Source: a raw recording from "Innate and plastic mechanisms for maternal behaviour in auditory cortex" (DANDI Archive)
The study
Mouse pups away from the nest emit ultrasonic distress calls, and virgin females can come to retrieve them while co-housed with a mother and litter. The authors imaged auditory cortex of female mice during sounds, to ask how much of its sensitivity to pup calls is innate and how experience and oxytocin shape it.

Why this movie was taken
It is one of many recordings made at several stages (naive baseline, first retrieval, 24 h later, 6 days later) to compare responses to calls. This C57BL/6 virgin was co-housed, tested for retrieval every 12 h, and imaged 24 h after first retrieving pups. Pup calls morphed in tempo (changed interval between syllables) were played; the session name includes call 71b, listed as prototypical. Sound times are not stored. In vivo two-photon imaging of a calcium indicator (type not recorded) in excitatory neurons; cells brighten as calcium rises with firing. One grey panel, about 3.9 frames per second, 59.14 s, from raw frames 1406-1639 of 2020. Running mean of 3 frames (0.8 s), slight smoothing, fixed contrast, enlarged 1.5-fold; no motion or bleaching correction. Scale not recorded; the picture may be rotated or mirrored. The clip was not chosen for its content and may be uneventful.

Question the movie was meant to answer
Do excitatory neurons in auditory cortex change their calcium signal while tempo-morphed pup calls are played, and if so, which cells and when?

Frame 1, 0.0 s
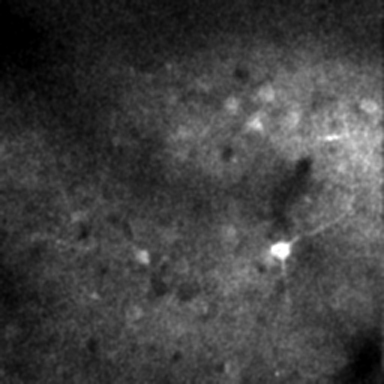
Excitatory neurons in this patch of auditory cortex carry a calcium indicator. When such a cell spikes, voltage-gated channels admit calcium, which the indicator reports as a rise lasting from a few hundred milliseconds to seconds, so at this frame rate we see bursts rather than single spikes. Thalamic and cortical inputs drive these cells, while local inhibition, unlabelled here, keeps responses sparse. In earlier work with mothers and experienced virgins, oxytocin shifted that balance and strengthened responses to pup calls. In co-housed virgins the bulk cortical response grew up to the first retrieval and was smaller 24 h later, the stage imaged here [PMC8387235]. The recording asks which cells respond when syllable tempo is altered.

At this moment most of the network looks quiet, or at least dim: a few somata rise faintly above a diffuse neuropil of labelled axons and dendrites. One neuron at the lower end of a dark elongated gap is far brighter than the rest, its soma filled and two processes traceable, one long enough to be a major dendrite. A triangular soma above the gap is also bright, though less so. Either may be firing strongly, but heavy indicator expression or chronic calcium loading would look the same in a single frame; a decline in place would argue for activity, provided the focus holds. A short bright segment elsewhere is probably a dendrite crossing the plane. The gap is probably a blood vessel or its shadow, and the small dark spots capillaries or unlabelled cells.

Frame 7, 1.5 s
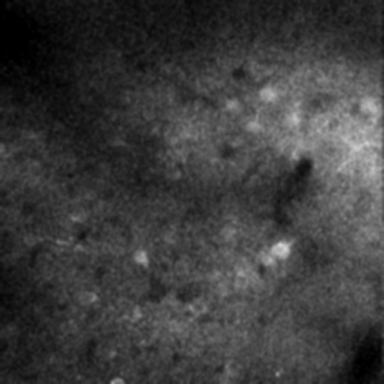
Two excitatory neurons recover from activity that began before the clip. The brightest soma, at the lower end of the vessel, loses about a third of its signal over these 1.5 s without moving, and its long process falls to half within about 0.5 s. The triangular soma above the vessel dims in parallel to roughly half. Pumps and exchangers clear calcium on about this timescale, and thin dendrites, with more membrane per volume, usually clear sooner than somata, so a finished burst in both cells is the simplest reading.

A small change of focus may add to it. The short dendrite segment right of the vessel vanishes and faint segments appear nearby, as would happen if the optical section moved slightly in depth, although separate brief dendritic signals would look similar. The vessel keeps essentially the same outline.

The soma beside the bright neuron becomes distinct, mainly because its neighbour fades. A cell cut by the lower field edge begins to brighten, which could be firing or entry into focus. No coordinated population response is evident yet.

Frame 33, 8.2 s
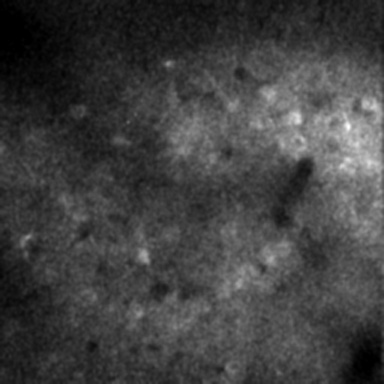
Several excitatory neurons become active almost together between about 2.8 and 4.1 s, the first group event in this clip. A triangular soma well to the left of and below the vessel, a different cell from the triangular one above it, jumps to the display ceiling by 3.3 s with an oblique process lit, then fades in place over about 4 s. That fast rise and slow fall fits a spike burst followed by calcium clearance and indicator unbinding. The cell at the lower field edge climbs from 1.5 s, peaks near 4.1 s and is faint by 5.9 s. An elongated soma to the upper left brightens from 3.6 s and stays up until about 7.2 s, so it probably kept firing. Far to the left a neuron shows a dim soma with processes radiating from it for about a second. Such near-synchrony suggests shared input, perhaps a call, but spontaneous cortical activity could do the same.

A thick branched process right of the vessel flares from 3.1 s, peaks at 3.6 to 3.8 s and is largely gone by 4.9 s. Spikes invading a large dendrite could explain this; the vessel barely changes, but a small depth shift cannot be excluded because tissue texture also changes near 3 s. Ring-shaped cells near the vessel at 8.2 s may be entering focus. Meanwhile the initially bright neuron dims to a faint ring, consistent with calcium recovery in a cell whose indicator is largely kept out of the nucleus.

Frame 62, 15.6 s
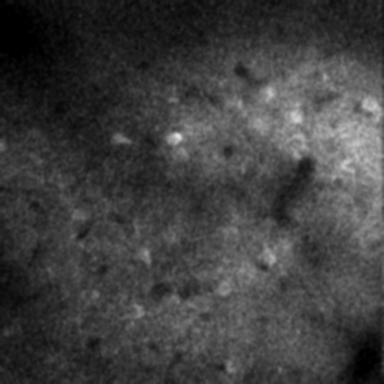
A second group of excitatory neurons fires, with onsets packed into about a second, and others follow in a stagger. The pyramidal-shaped neuron above the vessel, already dimming when the clip began, rises from 8.4 s and saturates by about 9.2 s, soma and several dendrites lit together. This fits a strong spike burst, with action potentials probably propagating back into the dendrites. A small ring-shaped soma left of and below the vessel peaks at the same moment, and the neuron at the vessel's lower end, which was the brightest cell at the start, begins a second rise that peaks near 10.8 s. Many cells starting within a second suggests a common drive, though the tissue texture also changes around 8.4 s, so small movement contributes to the faintest ones.

The pyramidal neuron's long dendrite falls to half by about 10.5 s, while its soma takes until about 12.3 s, consistent with faster calcium clearance in thin branches. The ring-shaped soma recovers faster, as after a weaker burst. The elongated soma far to the left, active earlier, peaks again near 12.0 s and then declines. At 15.6 s another soma, left of the pyramidal neuron, has just brightened. Different neurons may follow different syllables or calls, but spontaneous firing would look alike without sound times.

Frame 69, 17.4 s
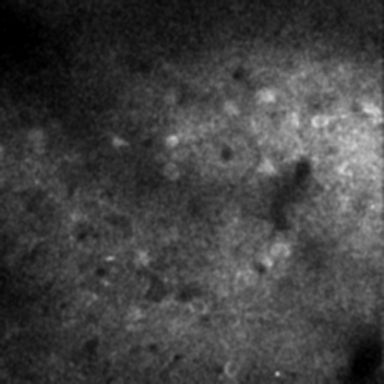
The tissue shifts under the focal plane between about 16.1 and 16.9 s, so much of the apparent change in active neurons is probably resampling. The large vessel goes from straight to bent, the ring-shaped cell at its upper end disappears, and a triangular soma beside it, dendrite fragments and other ring-shaped somata come into view together. Spiking would not reshape the vessel; a body movement by the mouse is one possible cause.

One neuron stands out as probably active. Above and to the right of the vessel, a ring-shaped soma with a thin process brightens abruptly by 17.2 s, after the vessel outline has largely settled. Soma and process rising together suggest a spike burst, with the dark centre being an indicator-poor nucleus, but a small further focus change could contribute.

The soma already bright at 15.6 s holds until 15.9 s, then dims. Calcium clearance is plausible, but its fall overlaps the shift. The soma below the vessel, brightest near 16.9 s, is equally ambiguous.

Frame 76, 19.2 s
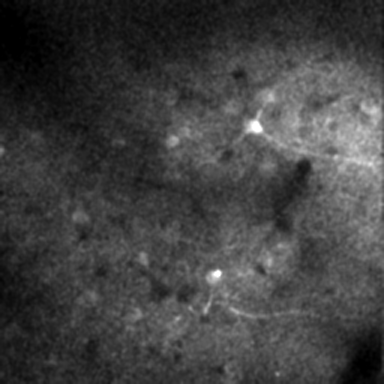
Two excitatory neurons fire strongly about a second apart. The first, below and to the left of the vessel, brightens by 17.9 s, sags slightly near 18.9 s and rises again by 19.2 s, so it is probably firing repeatedly rather than clearing calcium slowly. A stem below it and a long curved process light up with it and are probably its dendrites, though the curved one cannot be traced all the way to the soma.

The second is the same pyramidal neuron above the vessel that burst near 9 s. It is faint at 18.4 s and intense by 18.9 s, about 10 s after its previous onset. Its soma and the same long dendrite brighten together, as expected when a burst invades the dendrites and opens calcium channels there. Tissue texture shifts a little around 18 s, but that would not produce such a rise in only two cells. Most other somata do not join in, so activity is sparse here.

The ring-shaped cell I called probably active is nearly lost by 18.4 s together with its process. Such a brief signal could be a weak burst, but passage through focus now seems just as likely.

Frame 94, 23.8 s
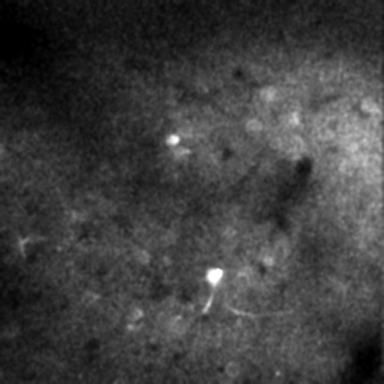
Activity persists in one excitatory neuron, returns in a second and dies away in a third. The pyramidal neuron above the vessel recovers: its long dendrite has faded by 20.0 s, but its soma takes until about 22.3 s to become dim. That order again fits faster calcium clearance in thin branches after a burst.

The lower neuron instead brightens further, reaching the display ceiling by about 20.0 s and staying there to 23.8 s. Slow clearance cannot explain a rise, so it probably kept firing; individual bursts are hidden by saturation. Its stem and the curved process weaken near 22 to 23 s and brighten again by 23.5 s while the soma stays bright, which fits a second burst, although small focus changes are possible.

The small soma left of the recovering cell, the one that first lit at 15.6 s, climbs again from about 20 s and holds a high plateau from 21.2 to 23.0 s, probably through repeated spiking. A short segment beside it lights near 22 s and may be its dendrite. A branched process far to the left appears by 23.0 s, but its soma is not visible. Firing remains sparse and varied in duration; its relation to the calls is unknown.

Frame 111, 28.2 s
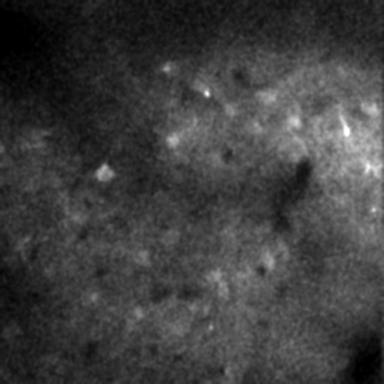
The strongly active neuron below the vessel winds down. Its soma holds near the display ceiling through 24.6 s, then dims to half by about 27.6 s, while its attached process fades by about 26.1 s. This order again fits firing that stops or slows, with calcium clearing first from thin branches. The last step by 28.2 s is less certain, because tissue texture changes around 27 to 28 s and fine structure shifts around the fading soma.

Other cells take over. A compact structure above the vessel, perhaps a small soma or dendrite, brightens from 25.1 to about 26.1 s and stays up, plausibly through spiking. The small soma left of the pyramidal neuron, which had been fading, climbs again to a second peak near 26.9 s, so it has probably burst once more.

A triangular to diamond-shaped soma far to the left appears at 26.1 s, fades, then returns brighter by 28.2 s. At the same moment a small structure near the top of the field brightens, and the branched process right of the vessel, last seen at 3.1 to 4.9 s, reappears with the same shape. Their joint onset suggests a second group event, either shared firing or one depth shift exposing all three.

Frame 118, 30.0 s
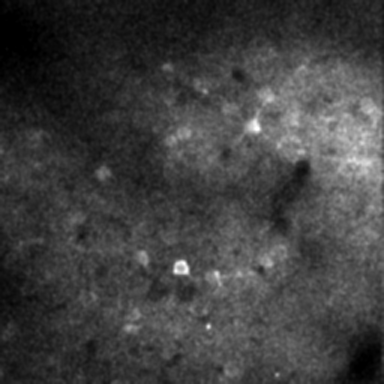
Two excitatory neurons that fired together once before become active together again. The ring-shaped soma left of and below the vessel is absent at 28.7 s, faint at 29.2 s and intense by 30.0 s. The pyramidal neuron above the vessel appears by 29.2 s and also keeps brightening, with processes extending from opposite sides of its soma. The same pair peaked near 9 s, and this is the pyramidal neuron's third burst, each starting about 10 s after the last. Repeated pairing suggests that they share an input. Spike bursts, probably repeated, would admit calcium over this period. The ring's dark centre shows that calcium signal is rising mainly in cytoplasm around an indicator-poor nucleus.

The focal plane probably moves as well: background texture changes more around 29 s than at most other times, and the branched process right of the vessel fades. A shift alone would not easily explain brightening that continues for another second in just these two cells.

The triangular soma left of and below the vessel rises briefly to a small peak near 28.9 s. The diamond-shaped soma far to the left fades in place from 28.7 s onward, with a thin process emerging above it. The fade fits calcium recovery; the process could be a dendrite now in focus.

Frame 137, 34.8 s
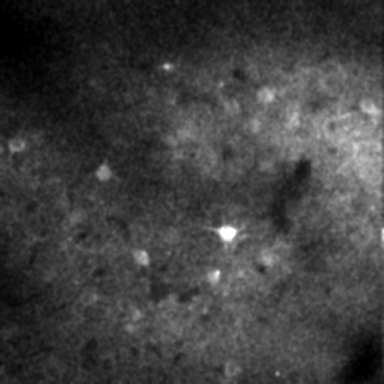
Activity passes to different excitatory neurons while the earlier pair recovers. The ring-shaped cell loses most of its signal by 31.5 s and is faint by 32.3 s. The pyramidal neuron above the vessel falls more slowly, to about half by 32.5 s, so it probably carried a larger calcium load or fired longer.

The soma just right of the ring cell, dim at 30.7 s, is intense by 31.5 s with a stem below it. This is the neuron that stayed bright from about 18 to 27 s, now firing again. The long curved process that accompanied it then does not light this time, so that process may belong to another cell or lie out of plane. The stem is gone by 33.3 s while the soma fades until 34.8 s, again consistent with faster dendritic clearance after a burst.

A neuron near the vessel's lower end, invisible at 34.1 s, rises within about 0.7 s to the display ceiling by 34.8 s, with several short processes radiating from its compact soma, so it has probably just fired a strong burst. The diamond-shaped soma far to the left and the small structure near the top of the field, which brightened together at 28.2 s, rise with it, as do a ring-shaped cell at the left edge and, weakly, the triangular soma. Shared input, possibly a call, would do this; the vessel and background texture change little, which makes a focus shift less likely.

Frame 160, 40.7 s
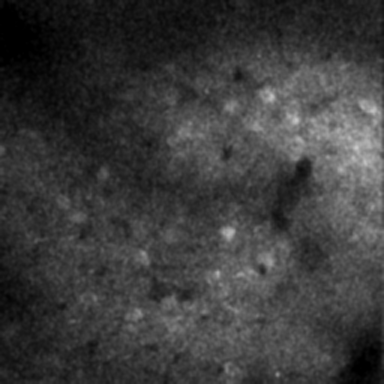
The active network falls quiet as calcium is cleared from the neurons that lit up near 34.8 s. The strongest, the compact soma beside the vessel's lower end, stays at the display ceiling through about 37.9 s, so it probably kept firing or took time to clear a large load, then dims to roughly half by 40.7 s. Its dendrites to the right and below are still clear at 36.9 s but essentially gone by 38.7 s, again ahead of the soma.

The diamond-shaped soma far to the left fades in place over several seconds, while the ring cell at the left edge and the small upper structure fade sooner. With vessel and background steady, this favours shared activity over refocusing.

At 36.6 to 37.6 s the neuron far to the left whose processes radiated at 3.6 to 4.1 s shows the same pattern again, with a faint soma at their centre. A brief burst fits, but a small depth change could also expose it. A soma above and left of the vessel rises modestly and fades. Finally, the long curved process below the compact soma lights near 40.2 s although the neuron it accompanied at 18 to 24 s stays dim, which weakens the case that it belongs to that cell. No comparably strong burst follows.

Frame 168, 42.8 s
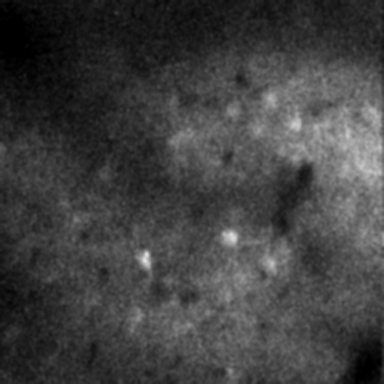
The quiet ends as one excitatory neuron fires a probable spike burst and another becomes more active. The triangular soma left of and below the vessel, which had burst at 3.3 s, is still dim at 41.5 s, brightens by 41.7 s and peaks around 42.2 to 42.5 s, with a thin process below it lighting up at the same time. By 42.8 s the process is weaker and the soma has lost part of its signal. The frame averaging blurs the exact onset.

The compact soma nearer the vessel's lower end rises more gradually from about 41.7 to 42.8 s, probably through added spikes, and a faint process appears on its vessel side. The small soma above and left of the vessel that was active from 15 to 27 s brightens weakly near 41.7 s, then fades.

The tissue is also slipping sideways: by 42.8 s it has moved by about an eighth of a soma's width, and the whole picture blurs, so the mouse has probably moved. The triangular soma peaks before most of this displacement, which favours firing. The end of its decline and the compact soma's slower rise are less certain. The curved process that flares at 41.0 to 41.5 s and then disappears does so without any bright soma, and remains ambiguous.

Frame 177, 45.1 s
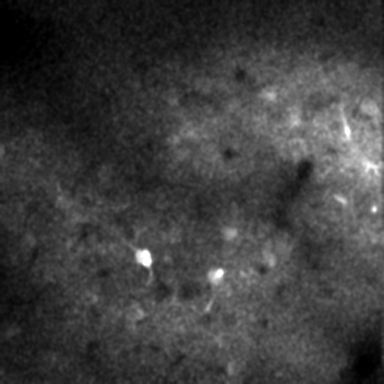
Two excitatory neurons fire probable spike bursts in turn, just after the tissue makes a brief sideways lurch. The displacement peaks at 43.0 s at about a fifth of a soma's width and is mostly reversed by 43.5 s, so the mouse has probably moved.

The first neuron, below the compact soma, is the one already active from 18 to 27 s and at 31 s. It is only a small spot at 43.0 s, but its soma and stem are bright by 43.5 s. The soma builds to about 44.8 s and is still bright at 45.1 s, so it probably kept spiking or is clearing a large calcium load. The long curved process lights with it again but is almost gone by 44.3 s. It could be a fast-clearing dendrite, but it also lit without this soma at 40 to 41.5 s and stayed dark during the 31 s burst. Meanwhile the compact soma recovers gradually.

The triangular neuron dims until 44.5 s, then saturates by 45.1 s, with processes visible above and below. This suggests a second, stronger burst about three seconds after the first. Repeated input, perhaps a call, is one possibility; arousal accompanying movement, or spontaneous firing, are others.

From 44.5 s the branched process right of the vessel lights in the same shape as at 3.6 and 28.4 s. Background texture changes sharply at 45 s, so a depth shift may help expose it.

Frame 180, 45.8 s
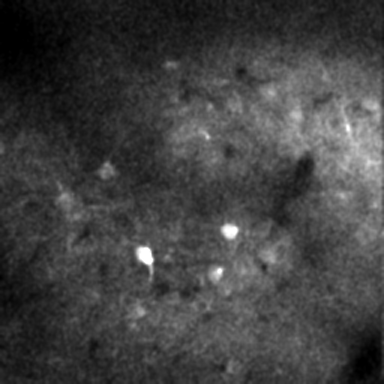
A third excitatory neuron joins the sequence, and others far away light up with it. The compact soma near the vessel's lower end, still recovering at 45.1 s, climbs through 45.3 s and is near the display ceiling by 45.8 s. It is probably a fresh spike burst roughly three seconds after this cell's previous, weaker rise. The neuron below it does the opposite: its stem is nearly lost by 45.8 s while its soma dims more slowly, consistent with calcium clearing first from the thin branch. The triangular neuron stays at the ceiling.

The diamond-shaped soma far to the left, the neuron with radiating processes near it, and the small structure near the top of the field all emerge between 45.3 and 45.8 s. The diamond-shaped soma and the top structure brightened together twice before, at 28.2 and 34.8 s, so joint firing is at least as likely as entry into focus. A shared drive would also explain why the compact neuron rises at the same time.

Movement still complicates this. The tissue shifts again by 45.8 s and its texture has just changed, and the branched process right of the vessel weakens as it does so. That fading may be calcium recovery or a change of plane.

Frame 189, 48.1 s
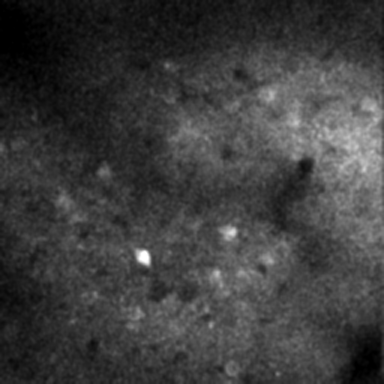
The excitatory neurons that fired in turn now recover together, and no strong new burst replaces them. The compact soma leaves the display ceiling soon after 46.1 s, rebounds briefly near 47.1 s, probably through a few further spikes, and falls to a modest, uneven glow by 48.1 s, while the neuron below it fades to a faint patch. Their decline in place fits calcium extrusion and indicator unbinding once spiking stops or slows.

The triangular neuron lags behind. Its lower process is at half by about 46.3 s and is lost by 48.1 s, yet its soma still saturates the display, though over a smaller area. It probably carries a larger calcium load or fired longer, and saturation hides how far it has fallen.

The diamond-shaped soma far to the left, its neighbour with radiating processes, the small top structure and the branched process right of the vessel all fade gradually over the same two seconds. The tissue has settled and the background texture is now stable, so calcium recovery after a shared event explains this better than a change of focus, although slow drift cannot be ruled out.

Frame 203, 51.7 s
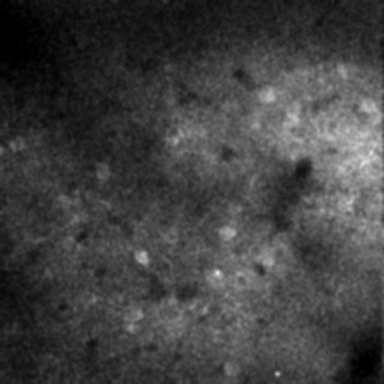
The network stays mostly quiet as the last strongly active excitatory neuron clears its calcium. The triangular soma is still intense at 48.6 s, then shrinks and dims in place to about half by 50.7 s and a modest glow by 51.7 s, with its processes already lost. This decline trails the compact soma's by several seconds, which supports a longer burst or larger calcium load.

A weak group event interrupts the quiet near 50 s. The ring-shaped cell at the left edge brightens clearly to a peak near 50.9 s, and the pyramidal neuron above the vessel and the compact soma make small bumps at 50.2 to 50.9 s. The pyramidal neuron's bump comes about 20 s after its last strong burst. The tissue moves slightly at the same time, so the smallest of these rises could be movement.

A long thin process to the right of the vessel lights up at 51.2 s and has nearly vanished by 51.7 s. It could be a dendrite or axon carrying a brief calcium transient from an out-of-plane neuron, or could be crossing focus. The neuron below the compact soma regains a small bright spot at 51.7 s, perhaps the start of renewed firing.

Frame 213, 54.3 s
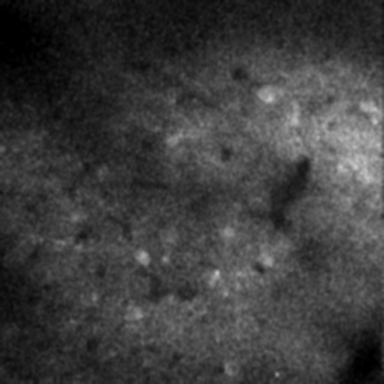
The cell bodies show only weak activity, and the clearest event is in a thin process. A curved segment to the right of the vessel lights up by 53.0 s, extends along its arc by 53.5 s, fades at 53.8 s and is gone by 54.3 s. The tissue is nearly still while it brightens, so a brief calcium transient in a dendrite or axon is plausible. No bright soma connects to it, however, and a thin process can slip through focus without visibly altering a large vessel.

The triangular soma, still recovering, rises slightly to a small peak near 52.7 s, and the neuron below the compact soma climbs modestly to 53.2 s before both dim again. These may be a few added spikes; the renewed firing was at most weak. A small spot beside the triangular soma likewise appears by 53.5 s and weakens by 54.3 s, perhaps a dendrite cut in cross-section.

The compact soma keeps fading towards its level before 34 s, more than 15 s after its first burst began. By 54.3 s a neighbouring ring-shaped cell is lost and a fine process emerges far to the left, so slight focus drift probably contributes to the late dimming.

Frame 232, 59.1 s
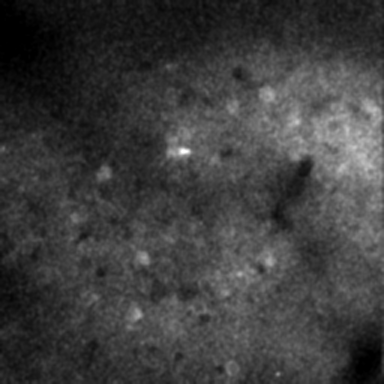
A distributed group of neurons lights up once more, and a further burst probably begins as the clip ends. Between 55.8 and 56.6 s the diamond-shaped soma far to the left, the triangular soma, the small structure near the top of the field and the branched process right of the vessel brighten together. The branched process has the same shape as at 3.6, 28.4 and 45.1 s, and the diamond soma accompanied its last two appearances, so this looks like the return of one co-active group. The tissue moves slightly at the same time, but its displacement differs between these events, so a single shift into one plane is a poor explanation. The branch fades within about a second, while the diamond soma declines over the next two. The soma below the triangular neuron rises more gradually to 57.3 s and then declines.

Left of the vessel's upper end, a short, intense structure is absent at 57.6 s, bright by 58.4 s and still bright at 59.1 s. A segment at this place also lit near 22 s beside an active small soma, so it may be a dendrite or the edge of a neuron. Its abrupt, lasting rise with little movement favours calcium entry, but recovery is not seen.

Activity thus remains confined to small groups to the end; without sound times, its link to the calls remains open.

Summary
Excitatory neurons in this auditory cortex patch fire sparsely, often in small groups that start within about a second, and several of the same cells fire repeatedly. Spikes admit calcium, the indicator reports it, and pumps, exchangers and indicator unbinding restore the dim state over seconds. Unlabelled inhibition probably helps keep most cells quiet. After a first cluster at 2.8 to 4.1 s, a pyramidal neuron above the large vessel burst from 8.4 s, again from 18.7 s and again from 29.2 s; a ring-shaped cell joined it the first and third times. A neuron below the vessel stayed bright from 17.9 to about 27 s and fired again at 31 s and 43.5 s. A compact neuron near the vessel's lower end burst by 34.8 s together with several distant somata, and the field quietened by 40.7 s. Between 41.7 and 45.8 s the triangular, lower and compact neurons became active in sequence, and all had largely recovered by 51.7 s. A last group brightened at 55.8 to 56.6 s and one more structure at 58.4 s. Tissue movement, largest sideways at 43.0 s and with the strongest texture changes near 29 and 45 s, makes many fainter changes ambiguous.

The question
Partly. Individual excitatory neurons do change their calcium signal during the recording. The best evidence is the pyramidal neuron above the vessel (from 8.4, 18.7 and 29.2 s), the lower neuron (from 17.7 and 31.0 s), the compact neuron (34.3 to 40.7 s) and the triangular neuron left of and below the vessel (from 2.8 s, and 44.8 to 51.7 s). Each rose quickly and faded in place over seconds. The ring-shaped cell peaked with the pyramidal neuron near 9 and 30 s. The onsets of many cells are more clustered in time, most clearly near 8.5, 31 and 45 s, than independent firing would give, which points to a common drive. The movie cannot show that calls were that drive, or that tempo mattered: sound times are missing, spontaneous or movement-related activity would look similar, and no earlier stage is shown for comparison.

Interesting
1. Processes often faded before their somata. The pyramidal neuron's long dendrite fell to half in 0.5 to 1.3 s in each burst, against 2.1 to 2.3 s for the soma. Thin branches may clear calcium sooner, having more membrane per volume; in visual cortex, too, somatic calcium events are slower than dendritic ones [PMC6974354]. I am moderately confident, since somata can saturate the display and processes slip out of focus easily. Fast multi-plane imaging with a calcium-insensitive label would separate these.

2. The pyramidal neuron's onsets came at 8.4, 18.7 and 29.2 s, with weak bumps near 39.2 and 49.4 s, so about every 10.3 s. Such regularity would be expected if it answered a sound repeated at fixed intervals and its response shrank, but a slow internal rhythm is possible. The field as a whole does not share this period, so it rests on one cell. Sound-aligned repeats with silent trials would test it.

3. A branched process right of the vessel appeared four times in the same shape (3.6, 28.4, 45.1 and 56.3 s). A diamond-shaped soma far to the left and a small structure near the top of the field joined the last three, and those two also rose together at 34.6 s. This could be one recurring ensemble. Confidence is low to moderate because slight tissue movement accompanied the last three appearances, perhaps exposing the process or reflecting arousal. Volumetric imaging with movement tracking would tell these apart.

